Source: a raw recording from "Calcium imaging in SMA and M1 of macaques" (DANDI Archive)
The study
The authors image projection neurons in deep layers of the supplementary motor area (SMA) or primary motor cortex (M1) of awake rhesus macaques, at rest or reaching to touchscreen targets for reward. They compare activity between conditions and test for synchrony and repeating sequences.

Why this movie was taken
It is one of many recordings made for that comparison, not chosen for what it shows. Female macaque Q, 5 years old, SMA, reaching-task session; reach times are not in the file. AAV-delivered GCaMP6f, mainly in projection neurons, brightens as calcium rises with firing. One-photon head-mounted miniscope through an implanted gradient-index lens. Left: raw fluorescence, mostly out-of-focus glow. Right: same field, dF/F above each pixel's 25th percentile in this clip, band-passed to remove glow (black 0, white +1.5%, asinh scale); active neurons appear as bright spots, fine speckle is noise, and tissue movement can outline vessels or steady spots. 200 frames, 0.3 s apart, 0 to 59.7 s; each averages 3 raw frames (10 per s), so brief changes are blurred. The excerpt was placed around one randomly chosen event from the authors' table. No motion or bleaching correction was made for this clip unless stated. Scale not recorded; the view may be rotated or mirrored.

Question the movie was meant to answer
Which SMA neurons change in calcium during a reaching session, when, and are any active together or in a repeating order?

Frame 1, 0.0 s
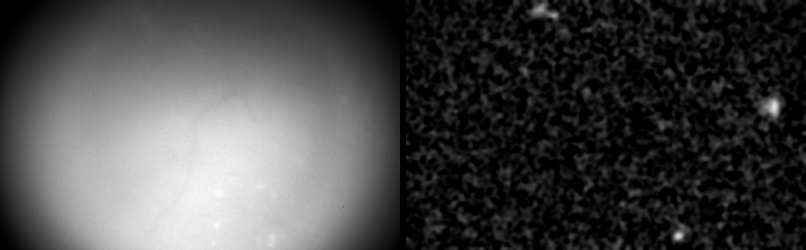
Deep-layer projection neurons of the supplementary motor area send motor plans toward M1, the striatum, brainstem and spinal cord. From other work, SMA cells fire around the preparation, start and ordering of self-paced movements, each with its own timing. When such a neuron spikes, voltage-gated calcium channels open, and GCaMP6f in the cytoplasm binds the incoming calcium and brightens within tens to hundreds of milliseconds; it dims over roughly a second or less as pumps and buffers clear the calcium, so a burst or sustained firing appears as a longer glow. The clip asks which cells do this while the macaque reaches, and whether they do so together or in order.

At the start, most of the population is near its own baseline. Three sites are raised: a compact one at one side, one near the lower border, and an elongated one at the upper border that could be two neighbouring cells. The lower one coincides with a spot already visible in raw fluorescence, supporting a labelled cell body. Several other bright raw spots show no rise, so they are probably strongly expressing or steadily calcium-loaded cells. A blood vessel absorbs light across the tissue. Since these three are already raised, their onsets and order are unknown, and so is any link to a reach.

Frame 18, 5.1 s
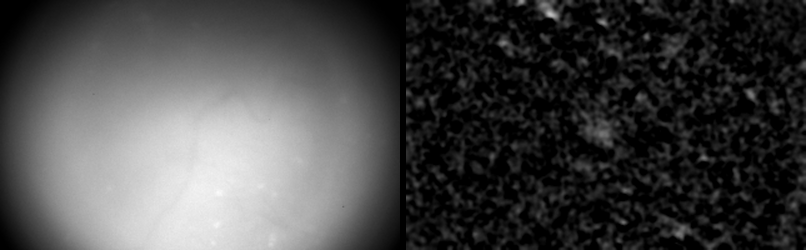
The neuron at the side of the field is returning toward baseline: it stays bright through 0.9 s, loses much of its signal by 1.8 s, then fades through a weak tail until it is almost lost in noise at 5.1 s. That tail outlasts the clearance expected of GCaMP6f after a brief burst, so its firing probably tapered off rather than stopping abruptly. The lower cell dims more gradually, remaining distinct at 3.3 s. The upper-border site seems to strengthen around 1.8 to 3.3 s, but the part that grows sits beside a steadily fluorescent cell, and other steady cells gain small rims displaced the same way. The tissue lies about a tenth of a cell-width from its average place, which explains the growth better than firing; the neuron's own core only fades. All three active cells are therefore winding down, and whether they started together was not recorded.

A small spot with a dark neighbour, beside the fading side cell from 0.9 s, is another such displaced cell. The diffuse central glow at 5.1 s might be out-of-focus cells or neuropil; it is too new to assign.

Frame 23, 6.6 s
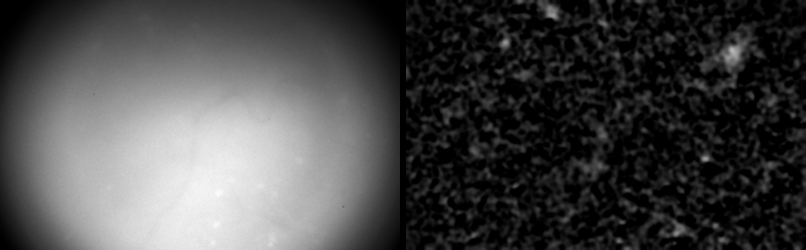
A new neuron, or a tight group, becomes active on the same side of the field as the first fading cell, several cell-widths from it toward the upper border. It is absent through 6.0 s, appears at 6.3 s and is brighter and broader at 6.6 s. A rise within two samples fits GCaMP6f reporting a fresh burst. The halo around its core is probably light scattered from a soma below focus, or calcium in its dendrites or neighbours.

The diffuse central glow is strongest around 5.1 to 5.7 s and nearly gone by 6.3 s. It could be a brief out-of-focus transient, but it lies along the blood vessel, so movement or a change in blood absorption may contribute. Tissue does shift: the vessel's bend is outlined at 6.0 s. The new site has no clear dark partner, which favours calcium.

The lower site stays weakly raised and does not join the new onset. The upper-border spot persists too, but beside a steadily fluorescent cell that tissue shift has displaced, so it says little about firing. With no reach times, the new burst's link to movement is unknown.

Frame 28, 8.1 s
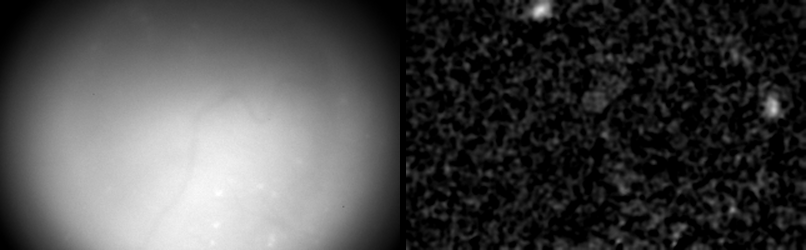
The side neuron that was fading at the start fires again. It is near baseline at 7.5 s, lights up at 7.8 s and is brighter at 8.1 s, in the place it held at 0.0 s. The separate neuron that burst at 6.3 s dims meanwhile through 6.9 and 7.5 s to a faint trace. That fade over about a second fits GCaMP6f releasing calcium after a short burst, without the long tail the side cell showed earlier.

Two other cells brighten at nearly the same time. A small spot nearer the lower border appears at 7.5 s, one sample before the side neuron, and is already fading by 8.1 s. The upper-border neuron rises from 7.8 s and is strong at 8.1 s, at the core it showed at the start; the spot that had glowed beside it is a steadily fluorescent cell displaced by tissue shift. Three overlapping onsets could reflect shared input, but a single coincidence cannot establish synchrony.

The vessel outline at 6.9 s and the patch in its bend at 8.1 s probably reflect tissue or focus shift or altered blood absorption, since the raw vessel's shadow is slightly weaker around 6.6 to 7.8 s; this further weakens a calcium reading of the earlier central glow.

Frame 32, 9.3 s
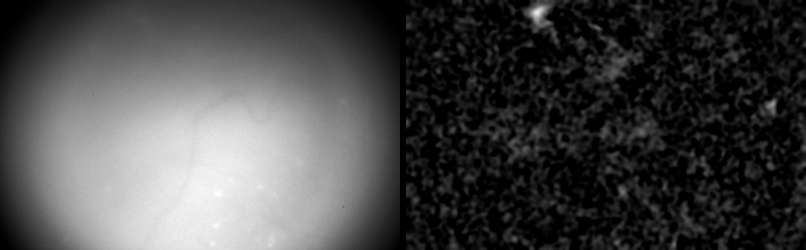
The two sites that brightened together at 8.1 s now part ways, so their overlap did not extend to shared sustained activity. The side neuron passes its peak: it dims by 8.4 s and is a small remnant by 9.0 to 9.3 s. A fade of most of the signal over about a second is what GCaMP6f would show after a short burst, as in the neuron that fired at 6.3 s. The upper-border neuron instead holds its signal for more than a second, strong through 8.7 s and only modestly changed by 9.3 s. A single burst should have decayed clearly by then, so it probably keeps firing.

The tail beneath the upper-border neuron at 9.3 s could be a dendrite, but a steadily fluorescent cell lies there and a thin streak appears nearby from 9.0 s, so tissue shift is likelier. Diffuse patches near the centre change shape and place between samples without a compact, soma-like core. They fit shifting background or neuropil better than an identifiable cell. No new neuron clearly joins.

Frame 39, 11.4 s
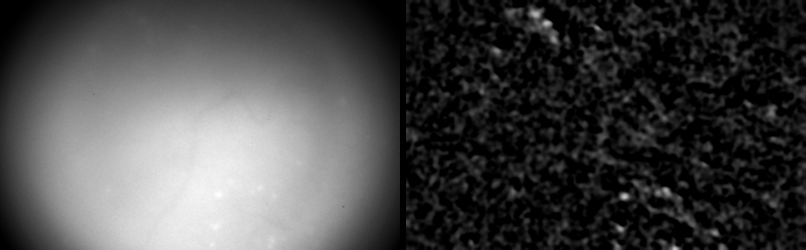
The upper-border neuron is winding down: its core stays raised through 9.9 s, then dims slowly and is much weaker at 11.4 s. A decline spread over about two seconds is slower than GCaMP6f's own decay, so its firing probably tapered off rather than ending at once.

The cluster of spots emerging together near the lower border is probably not a synchronous ensemble. They grow gradually from about 9.9 s, and at 11.4 s several lie beside steadily bright raw cells, offset in the same direction, with vessel-like streaks among them. Tissue shift of constantly fluorescent cells explains this better than shared firing, although a small calcium rise could be hidden within it.

The upper neuron's tail, now a separate peak, also lies just beside a faint raw spot, so displacement of a neighbouring cell is likelier than a dendrite. The edge neuron's remnant lingers weakly, while the diffuse central patches fade without forming a cell-like core.

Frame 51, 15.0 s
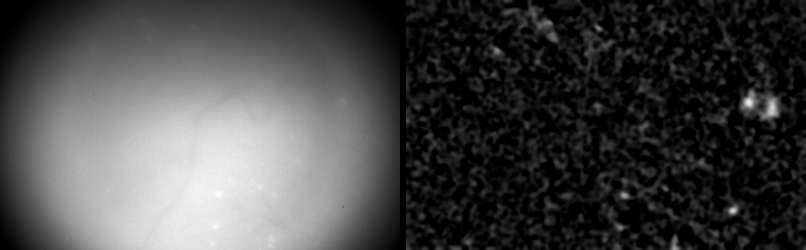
Two neighbouring neurons near the edge become active together: both are faint through 14.7 s and bright at 15.0 s. Such a rise fits spike-driven calcium entry, especially as the lower vessel streaks have faded by then. The outer site is the side neuron that was active at the start and again at 7.8 s. The inner site lies on a faint raw spot, supporting a labelled soma; its earlier faint rim was displaced steady fluorescence, so this is its first clear burst. It is well separated from the neuron that fired at 6.3 s. Their joint onset could reflect shared input, though overlapping scattered light is also possible.

The compact spot nearer the lower border that flashed at 7.5 s appears again at 13.5 to 13.8 s, dims by 14.4 s and returns at 14.7 s, one sample before the pair. The tissue drifts smoothly meanwhile, so two brief bursts are likelier than movement. This spot also led the side neuron by one sample at 7.5 s. Two instances hint at a repeated order, but they are too few to exclude chance.

The upper-border core keeps fading. Its tail strengthens alongside the lower streaks at 12.6 s and then weakens with them, further favouring tissue shift over dendritic calcium or a synchronous ensemble.

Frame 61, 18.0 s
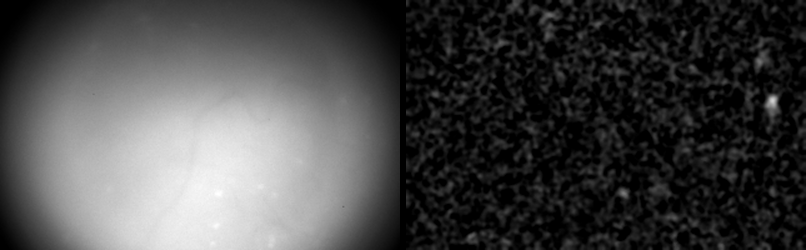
Activity at the edge passes from the pair to what is probably a third, closely packed neuron. The inner neuron dims by 15.6 s and leaves a weak tail that is lost by 17.4 s, as expected when calcium clears after a short burst. The outer neuron stays bright longer and fades by 16.5 s. The outer signal then rises again from 16.8 s, is sharp at 17.1 s and still strong at 18.0 s.

This new peak sits about half a spot-width from the outer neuron's, toward the upper border, while the tissue hardly shifts between 16.5 and 17.1 s and the inner cell's remnant does not move. A second outer neuron is therefore likelier than one cell bursting twice, although an active dendrite of the first is not excluded. If so, the pair simply ended its joint episode and neither member has clearly fired again, so this rise says little about their shared input.

The lower-border spot fades over about 1.5 s, which strengthens the calcium reading. The upper-border sites sink toward noise. A faint patch above the pair at 15.3 to 15.6 s does not persist and is not clear firing.

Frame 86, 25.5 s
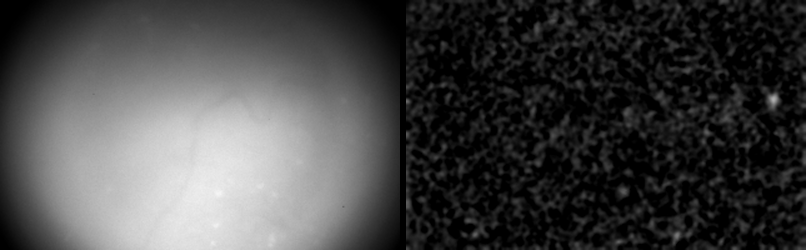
The second outer neuron dominates the edge and probably fires in repeated bursts, while a separate neuron near the lower border produces the largest transient. The outer cell's calcium stays high through 19.2 s and declines by 22.8 s. It is stronger again at 23.1 s, weak at 24.3 s and bright from 24.6 to 25.5 s. GCaMP6f decays too quickly for one early burst to explain this, so new spikes are probably renewing the calcium. Its peak stays in almost the same place throughout, which supports one source. Neither the inner neuron nor the first outer cell shows a comparable rise.

The lower-border neuron, just beyond the vessel's lower limb, is absent at 21.6 s, appears at 21.9 s, peaks at 22.2 s and has lost half its signal within about 0.6 s. That is the sharp shape expected of a single short burst, and its edge neighbour was then between bursts, so the two did not fire together.

A faint site above the pair is raised at 18.0 to 19.2 s, then weakens; it could be another cell. The upper-border spots at 21.6 to 23.1 s lie on a steadily fluorescent cell, so tissue shift is likely. The lower spot that had fired with the pair flashes briefly at 21.0 to 21.3 s without them.

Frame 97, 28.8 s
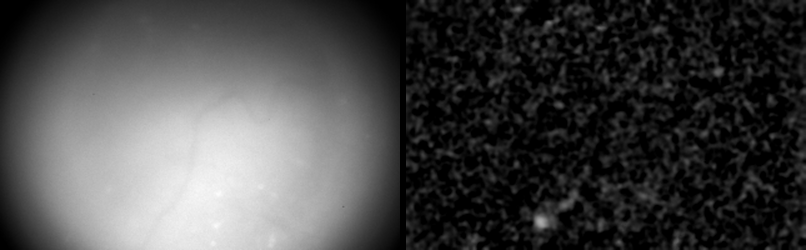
Activity moves away from the second outer neuron. Its calcium falls from 25.5 s to a faint trace by 27.0 s and is lost by 28.2 s, so the repeated bursting has paused. A different cell, among the steadily bright lower ones, brightens at 26.1 s as the outer neuron dims, remains raised through 27.0 s and fades by 28.2 s. This compact transient fits a short burst, possibly with a second one. Another small site, beyond the vessel's bend toward the edge, flashes at 27.3 s and is fading at 27.6 s, as a very brief burst would.

A further site, beside the vessel's lower limb, is absent at 27.9 s, appears at 28.2 s and is brighter at 28.8 s. Its soma-like core and soft halo suggest a newly firing neuron slightly out of focus. The streak leading from it could be a dendrite, but it runs beside the vessel, which sharpens in the raw view, so tissue or focus shift is likelier and may add to the spot itself.

These cells peak one after another, but one pass cannot establish a sequence. The central patch at 26.1 s and the weaker ones along the vessel bend afterward again favour displacement over firing.

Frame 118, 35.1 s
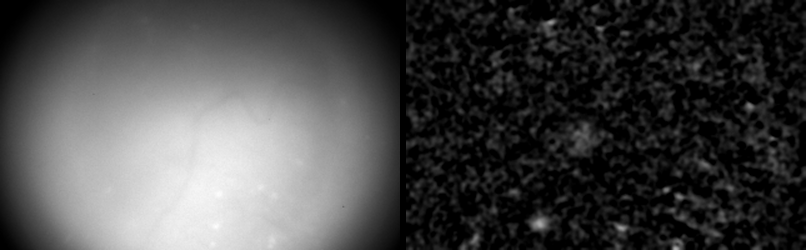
The neuron beside the vessel's lower limb has become the main active cell and probably fires for several seconds. Its calcium is higher by 30.0 s, dips at about 32 s, peaks at 33.0 s, then falls through 34.2 s to a weaker signal at 35.1 s. GCaMP6f would have dimmed long before then after one burst, so new spikes probably renewed the calcium from 32.4 s, before firing slackened. The soma-like core keeps its position and strengthens while the neighbouring streak largely fades, so displacement now looks a minor contributor to this spot.

The small site beyond the vessel's bend brightens again at 32.4 s, as the main neuron's second rise begins, and fades by 33.9 s, with a weaker flash at 34.5 s. It had also flashed about a second before the main neuron's first onset. That is suggestive of shared input, but two loose pairings could be chance.

By 35.1 s the tissue has shifted by about a tenth of a cell-width, and scattered, similarly slanted streaks appear, which fits displacement rather than a synchronous ensemble. A diffuse central glow without a core appears as well. It is about twice as wide as the active cells and has no bright raw spot beneath it to displace, so an out-of-focus neuron is about as plausible as a shift.

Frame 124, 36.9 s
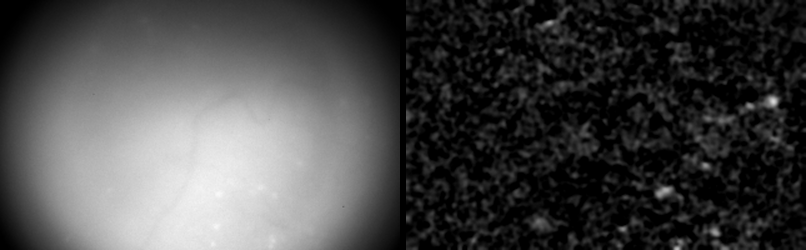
The second outer neuron has probably started firing again: its place is dark through 36.3 s, then holds a compact, bright spot at 36.6 s that is only slightly weaker at 36.9 s. So abrupt a rise, without a dark partner, fits calcium entry during a short burst. Its inner neighbour stays weak and steady throughout, as a slightly displaced but silent cell would. A cell near the lower border, lying on a faint raw spot, also jumps between 36.3 and 36.6 s. The jump is more abrupt than the slow tissue drift, so it probably fired too. Two well-separated onsets in one sample could reflect shared input, but this is a single instance.

The neuron beside the vessel's lower limb finishes its long episode, still distinct at 35.7 s and only a faint trace by 36.9 s. Activity thus passes to the edge, but this handover alone is not a repeating order.

The central glow peaks at 35.4 to 35.7 s and fades in place by 36.9 s, while several streaks persist through 36.3 s. Their different timing modestly favours an out-of-focus neuron for the glow.

A spot among the steadily bright lower cells strengthens at 36.9 s, but it follows the tissue drift, so displacement explains most of it.

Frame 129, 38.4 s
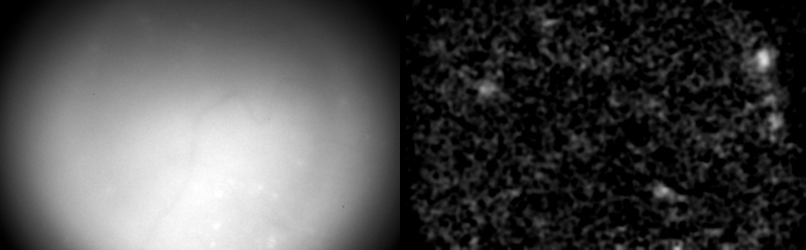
Several neurons may have been recruited almost together: at 38.4 s a bright site appears above the edge pair, a weaker one just below the outer neuron, and another across the field. The upper site is already faint at 38.1 s, so its rise over two samples fits calcium entry during a burst; the other two emerge within a single sample. Their cell-sized cores and separation make scattered light from one cell unlikely, and shared input is possible. However, both margins of the field darken in the same sample, so movement or a change in overall brightness could contribute. Whether the sites fade at GCaMP6f's pace will test this.

The outer edge neuron's calcium clears from 36.9 s to a faint trace by 38.1 s, as expected after a short burst. Its weak inner neighbour fades late, between 37.8 and 38.1 s. The neuron beside the vessel's lower limb sinks into noise. The spot among the steadily bright lower cells persists with little net change, so it does not join the new rise.

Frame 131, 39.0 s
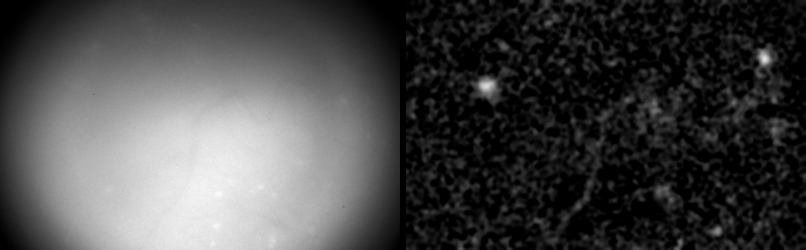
Two widely separated neurons now stand out as probably firing in overlapping bursts. The neuron across the field from the edge cells goes from weak at 38.4 s to strong at 38.7 s and stays bright at 39.0 s. The cell above the edge pair was already bright and keeps a compact core through 38.7 s, becoming slightly smaller by 39.0 s. Both signals outlast the darkening of the margins, which coincided with a brief brightening of the whole raw field by about 2.5% and has largely lifted by 39.0 s, so calcium is now likelier than an overall brightness change. The upper cell leads by roughly one sample. Shared input is possible, but one overlap could be chance.

The third candidate, below the outer edge neurons, holds its level through 38.7 s and dims by 39.0 s without disappearing, so a weaker burst there remains possible. The cell near the lower border brightens again at 38.7 s and weakens by 39.0 s, possibly a brief burst just after the others. Different stretches of the vessel are outlined in turn, so tissue is still shifting, and the flickering spot among the steadily bright lower cells remains ambiguous.

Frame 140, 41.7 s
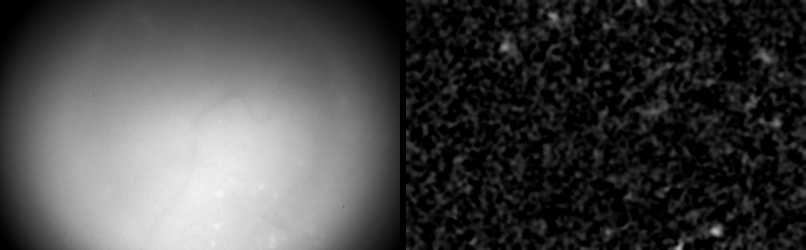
The two neurons that overlapped at 39.0 s now part ways, so their shared onset did not lead to shared sustained firing. The cell across the field loses about half its signal by 39.6 s and leaves a trace by 40.8 s, the pace expected as GCaMP6f releases calcium after a burst. The cell above the edge pair stays raised through 40.2 s and is still visible at 41.7 s, so it probably kept firing at a lower rate.

The site first seen weakly at 38.4 s, below the outer edge neurons, now bursts clearly: its calcium rises from 39.6 s to a peak around 39.9 to 40.2 s, then falls, staying faintly raised through 41.7 s. Its peak lies more than a cell-width from the outer neurons that fired earlier and stays where it was at 38.4 s, so it is a separate lower edge neuron and was probably a real participant then. The outer neurons themselves are quiet, and the inner site's weak signal fits slight displacement of a silent cell.

The lower-border cell strengthens last, at 41.4 s, and holds at 41.7 s. Two weak spots near the upper border lie at faint raw spots, so displacement remains possible. No earlier order is clearly repeated.

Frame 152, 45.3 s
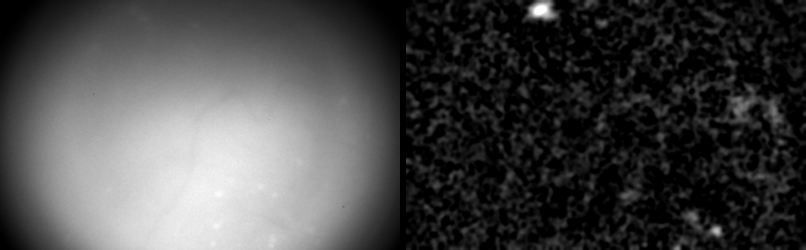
A neuron at the upper border starts the strongest burst of this interval, at the core that was active at the start and at 8.1 s. Its calcium begins to rise at 43.5 to 43.8 s, is much higher by 44.7 s and still high at 45.3 s, so firing probably continues past the first spikes. A weak spot beside it, present through 43.5 s, remains briefly as a tail while the bright core appears to one side. It lies on a steadily fluorescent neighbour that shows whenever the tissue shifts that way, so it need not be firing.

The lower-border cell strengthens sharply in the same sample, 43.8 s, and stays raised to 45.3 s. A compact neighbour peaks at 44.7 s, then weakens, possibly a brief burst. The matched onset of two distant cells suggests shared input but does not prove it.

The lower edge neuron's calcium rises again at 42.6 to 43.2 s and fades through 44.7 s, before the inner region brightens diffusely at 44.7 to 45.3 s. The inner glow lacks a firm core, so neuropil or an out-of-focus cell may contribute. It is therefore weak evidence for any firing order among the edge cells.

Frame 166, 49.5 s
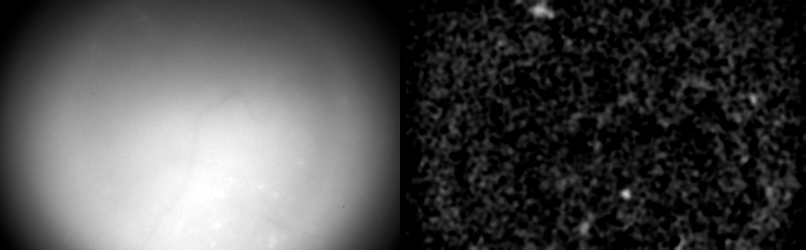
The upper-border neuron is ending its long burst. Its calcium stays high through 45.9 s, then declines slowly over more than three seconds to a smaller signal at 49.5 s. GCaMP6f clears faster than that, so spikes probably continued at a falling rate. The lower-border cell that shared its onset dims by 46.5 s but bursts again at 46.8 s and is weak by 48.0 s, without any matching rise at the upper border, so shared input does not bind them throughout. The lower edge neuron rises weakly at 46.5 s, one sample before that second burst, as it also did at 38.4 s; two cases are too few to call an order. The compact neighbour fades sooner, and the inner edge glow dissolves without forming a core.

The vessel brightens along most of its winding course from 46.8 to 48.9 s as its raw shadow softens, then fades from the dF/F view as the shadow sharpens. This fits focus shift or altered blood absorption, not neurites firing. A compact spot appears at 46.8 s on a steadily bright raw cell. It persists at 49.5 s after the vessel outline has largely faded, which modestly favours sustained calcium, though displacement remains possible. The spot by the vessel's lower limb emerges with the vessel streaks and is less certain.

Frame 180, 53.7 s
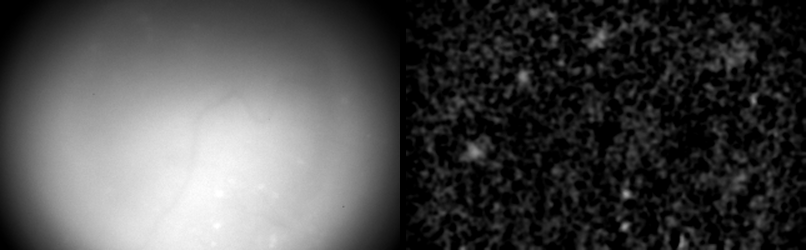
Up to 52.2 s the population is quietening, one brief burst interrupts it, and then several neurons may be recruited almost together. The upper-border neuron's calcium is still clear at 51.0 s, weak by 52.2 s and essentially lost by 53.1 s, so its firing probably tapered off over many seconds. The lower-border neuron that burst at 22.2 s rises again at 52.5 s and is fading by 53.1 s, about the pace of GCaMP6f after a few spikes.

At 53.4 s three well-separated, soma-sized sites begin to emerge in the upper and lateral field, all absent at 53.1 s, and they stand out by 53.7 s. So quick a rise fits GCaMP6f reporting near-coincident bursts, perhaps from shared input. Faint haze brightens at the centre and upper corner at the same time, so neuropil calcium or a brightness or focus change may contribute; the corner haze lies over the neuron that burst at 6.3 s. The order of the sites is unresolved.

The spot on the steadily bright raw cell persists, joined by a second on another such cell below it, while vessel-like streaks appear nearby and the raw cells look crisper, so a focus shift is at least as likely as calcium there. The flickering lateral spot also lies on a faint raw cell and joins a curved streak at 51.6 s, so it is equally uncertain.

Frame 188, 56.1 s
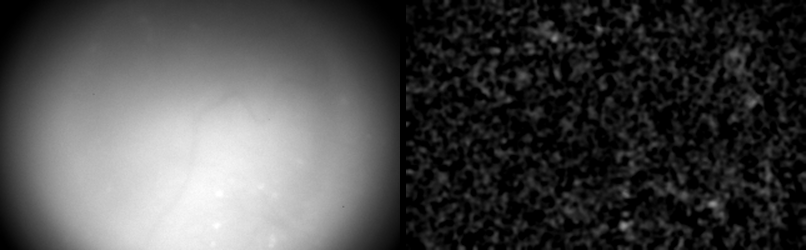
The near-coincident recruitment suggested at 53.7 s does not develop into shared sustained activity. The lateral neuron's calcium falls by 54.3 s and is lost by 54.6 s, about the pace of GCaMP6f clearing a short burst. The site between it and the upper border stays distinct through 55.5 s and is only a trace by 56.1 s, so its firing probably tapered over one to two seconds. The uppermost site nearly vanishes within one sample, making it the least secure as a burst. The haze in the upper corner gathers at 54.0 to 54.6 s exactly where the soft-edged neuron fired at 6.3 s, then is gone by 55.2 s, so that neuron probably fired again, more weakly and about one sample after the others. The central haze shifts and flickers without a core, so neuropil or brightness changes probably contributed.

The opposite lateral spot peaks around 54.0 to 54.6 s beside a dark partner, just as the tissue reaches its largest sideways shift, so displacement of a steadily fluorescent cell explains it. Of the two spots on bright raw cells, the upper fades while the lower persists; unequal calcium is possible, but focus shift remains likely. A weak spot near the lower border at 56.1 s is too new to call a burst.

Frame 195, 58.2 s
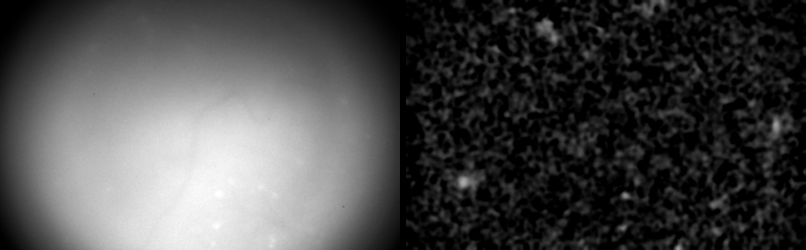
Two widely separated neurons begin to brighten almost together as activity near the lower border subsides. One is the lower edge neuron, faint at 57.9 s and stronger at 58.2 s; the other, across the field, is at most a trace at 57.9 s and then bright and soma-sized. Such quick rises fit spike-driven calcium entry, with the edge cell leading by about one sample. Shared input is possible, but the second cell rests on a single sample, so its decay must confirm a burst.

An upper-border site strengthens from 56.4 s and stays raised to 58.2 s. It lies beside a faint raw cell and grows as the tissue shifts back the way it did around 12 s, so displacement explains it better than sustained firing.

The lower-border spot from 56.1 s persists through 56.7 s and is nearly lost by 57.6 s, supporting a brief burst. The neuron that burst at 22.2 s flashes again for one sample at 56.4 s, and another lower-border cell, active earlier from 36.6 to 48 s, rises weakly at 57.3 s and sinks by 57.9 s. These brief, separate events show no common onset. The lower of the two spots on bright raw cells is lost by 57.9 s while its partner weakly remains, leaving unequal calcium and focus shift both open.

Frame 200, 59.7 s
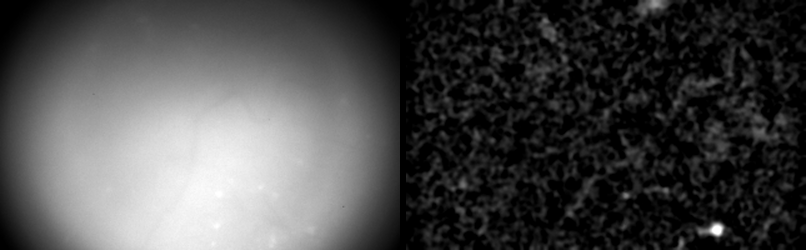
A neuron at the lower border starts the clearest burst of the closing seconds. Its calcium is close to baseline at 58.2 s, jumps at 58.5 s, climbs through 59.1 s and stays high to the end, so spikes probably keep renewing it. It holds the place of the lower-border cell that was active between 36.6 and 48 s. The cell also becomes more distinct in raw fluorescence, which favours calcium. A thin streak beside it, longest around 58.5 to 58.8 s, fades while the core stays bright; it could be a dendrite, but a shifting vessel edge is as likely.

The pair that brightened at 58.2 s does not hold together. The neuron across the field peaks at 58.8 s and has lost more than half its signal by 59.7 s, confirming a short burst. The lower edge neuron loses its core by 58.5 s and only flickers, so that near-coincidence is now doubtful. One upper-border site fades while another strengthens modestly.

Across this minute, neurons mostly fire in separate, sometimes overlapping episodes. The lower edge neuron came just before the lower-border cell at 38.4, 46.5 and 58.2 s, but each also fired without the other, so no order is established, and none can be tied to a reach.

